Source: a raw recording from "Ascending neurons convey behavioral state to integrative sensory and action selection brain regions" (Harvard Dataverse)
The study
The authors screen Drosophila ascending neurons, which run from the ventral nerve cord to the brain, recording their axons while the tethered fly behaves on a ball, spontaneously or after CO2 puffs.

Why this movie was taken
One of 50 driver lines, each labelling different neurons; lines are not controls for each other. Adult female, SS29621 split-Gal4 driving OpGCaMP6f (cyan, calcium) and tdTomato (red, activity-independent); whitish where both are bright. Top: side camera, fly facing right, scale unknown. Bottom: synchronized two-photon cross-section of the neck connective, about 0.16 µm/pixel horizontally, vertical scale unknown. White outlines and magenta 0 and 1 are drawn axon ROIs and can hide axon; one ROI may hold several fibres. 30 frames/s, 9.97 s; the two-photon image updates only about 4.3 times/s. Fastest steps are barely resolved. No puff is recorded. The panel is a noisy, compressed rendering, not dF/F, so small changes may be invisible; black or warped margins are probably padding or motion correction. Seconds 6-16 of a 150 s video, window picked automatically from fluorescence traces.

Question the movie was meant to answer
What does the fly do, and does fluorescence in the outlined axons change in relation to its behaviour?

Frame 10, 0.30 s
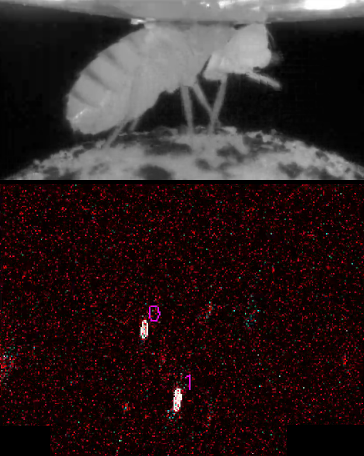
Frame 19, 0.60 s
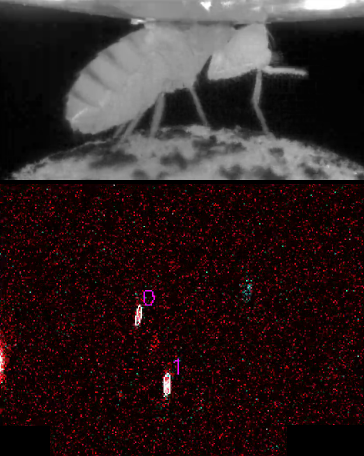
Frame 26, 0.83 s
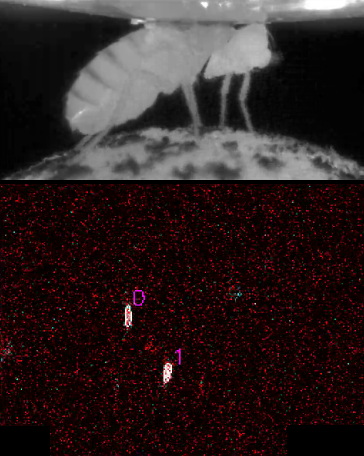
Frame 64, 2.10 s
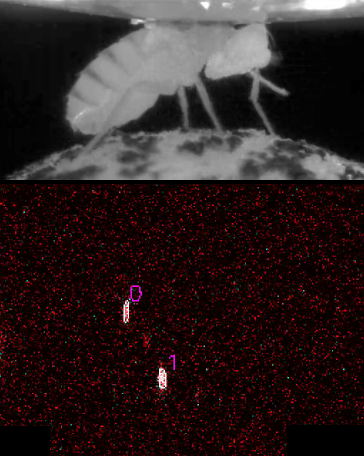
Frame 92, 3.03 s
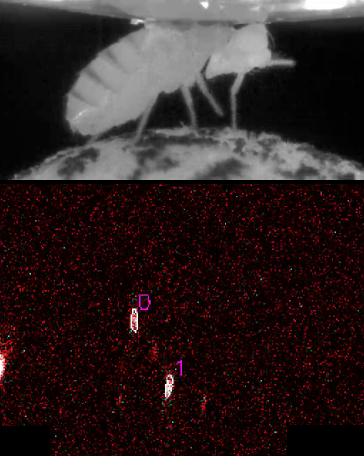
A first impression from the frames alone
The unoutlined profile is one recurring structure with a fixed offset from ROI 0, and its activity looks opposite to the outlined axons. Seen: each time it appears (0.27-0.83, 4.27-4.53, and 6.50 to about 9.5 s) it lies about the same lateral distance from ROI 0, roughly 0.3 of the panel width, although both move a lot. That fits one real fibre in the connective and not scattered noise. At 1.13 and 1.70 s, when its OpGCaMP6f is nearly gone, a few tdTomato specks seem to remain at the same offset, so it may still be in the plane with low calcium. It is fullest during and after grooming, when ROI 0 and ROI 1 dim, and very faint during most of the fast walking. Inference: this could be a second labelled ascending type with reciprocal tuning, such as high in rest, grooming or slow posture-adjusting states. It weakens the earlier reading that focus explains its changes equally well, but the tdTomato specks are near noise level. Its appearance at 4.27-4.53 s, inside the vigorous bout, is an exception.

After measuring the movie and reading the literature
Overlooked fibre-like spot flickers independently of outlined neighbours
In one fly's neck, a faint spot that the authors did not outline, probably a nerve fibre, brightens in its calcium colour when fast walking gives way to grooming and slower stepping; in one stretch it is still in view while its calcium signal is low, and it is not a simple mirror image of the outlined fibres.

Not tested, because the data are not here: what cell this is, whether it recurs in another SS29621 fly, and whether it follows behaviour over the full 150 s. Everything below is one fly and one change of behaviour.

The reader asked whether a faint cyan spot beside the outlined axons is a real fibre, and whether it works opposite to them. The first is likely; the second is not shown.

The spot is one structure. In 15 of 43 bright samples it sits 110 px to the side of ROI 0 with lateral scatter under 3 px, and follows ROI 0 as the connective moves. It is visible in single frames.

Is it still in the plane when its calcium is low? For one stretch, yes. At 4.8-6.2 s, the last of the fast walking, tdTomato exceeds the 95th percentile of 130 control positions in 5 of 6 samples and averages 0.80 of its high value, while green is 0.15. Elsewhere the evidence is weaker. At 1.3-4.1 s tdTomato passes in only 3 of 12 samples. Over the 13 lowest-calcium samples red falls to 0.48 and green to 0.11, but in this rendering a dimmer part of the same spot also loses green faster than red (0.29 against 0.52). Plane or alignment may thus explain part of the early dimming, and the fold change is exaggerated by contrast. Against a pure focus account, the signal does not follow ROI position, edge structure or neighbouring red.

The fly walks fast until about 6 s, lifts its forelegs to groom until about 7.3 s, then steps more slowly. The brightest samples number 2 of 26 before the stop, 5 of 5 in grooming and 9 of 9 in slower stepping, so neither rest nor grooming alone fits. The link with ball motion (rho -0.50, uncorrected p 0.03) is absent before the stop (-0.13).

Opposition to the outlined axons rests on that one transition. Before it the correlation with ROI 0 is 0.01; with the step removed it is -0.26, though it stays negative afterwards (-0.46). At 4.1-4.8 s both are high; at 1.3-4.1 s both are low. 'Partly independent' fits better than 'reciprocal'.

Four other lines show no evident matching spot, but they are not controls. The nearest paper is the source, which reports walking, rest and grooming ascending neurons in other lines; I found no passage on this line. Descending fibres show a similar mixture. What remains new is one unoutlined, probable fibre worth an ROI in the raw stack.

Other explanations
1. Plane, depth or alignment change explains most of the variation (about 0.2). For: red halves when green is low; red passes in only 3 of 12 samples at 1.3-4.1 s; display nonlinearity exaggerates green loss. Against: 5 of 6 samples at 4.8-6.2 s; no relation to ROI position, edge structure or ROI red.
2. Non-neuronal or autofluorescent structure (about 0.1). For: mostly green, weak red, unoutlined, no anatomy. Against: a constant source should change both channels together, and at 4.8-6.2 s it does not; it moves with the axons.
3. Noise or compression (about 0.02). Against: fixed offset, 130 controls.
4. Bleed-through of green into red (about 0.03 as full account). Against: red is strong when green is weak at 4.8-6.2 s.
The five explanations above, with the fibre at 0.65, are alternatives for the spot.
Separate question, the 'opposite' claim: the correlation comes mainly from one change of state (about 0.8), because it is absent before 5.95 s and two rises (0.2-1.2, 4.1-4.8 s) occur without a fall in ROI 0. Against this: a negative relation does persist after 5.95 s.

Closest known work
Nearest, opened in passages: PMC10076225, the source. Ascending neurons of different lines encode resting (SS27485), walking (SS29579) and eye grooming (SS25469). Same preparation and states; each is an outlined ROI in another line. Left as new: only that SS29621 shows a further, unoutlined spot with its own fluctuation, in one fly.
PMC9605690 (opened in passages): among descending fibres about 60% encode walking, about 15% head grooming, very few resting. Same mixture of codes in the connective; descending cells, quantified over five animals.
PMC6197219 (opened in passages): coronal connective imaging with GCaMP6s and tdTomato during walking and grooming; same method, different cells.
PMC12222017 (search abstract only): connectome of ascending and descending neurons; no activity.
PMC11446846 (search abstract only): halting circuits; not this fibre.
The SS29621 search returned no paper whose shown text names the line.

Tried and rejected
Reciprocity from the raw ROI correlation: absent before 5.95 s, reduced by removing one step. Pure rest coding: 9 of 9 samples at 7.4-9.4 s are high while stepping. Pure grooming coding: same, and foreleg motion gives circular p 0.10. Pooled low/high ratio as a decisive test against dimming: downgraded after the display check; ratios are stable for thresholds of 3-6 SD (tdTomato 0.46-0.51, green 0.11-0.16). Display check on the left-edge structure: green is roughly proportional to red in dim tiles (0.16-0.25) but superlinear when bright (0.52).
Could the rendering, averaging or excerpting have made it? Projection: no, single plane. Averaging: the spot is visible in single frames, but tdTomato at low calcium depends on averaging few samples. Contrast: 88% of green background pixels are near black, so faint calcium may be clipped and fold changes exaggerated. Excerpting: yes for the behaviour link, since the window was picked from fluorescence traces and holds one transition. ROI interiors include outline pixels and ROI 1 nears saturation; ROI 0's halo fell too (12.6 to 7.1). Ball direction was not relied on, because texture tracking wraps in fast walking.

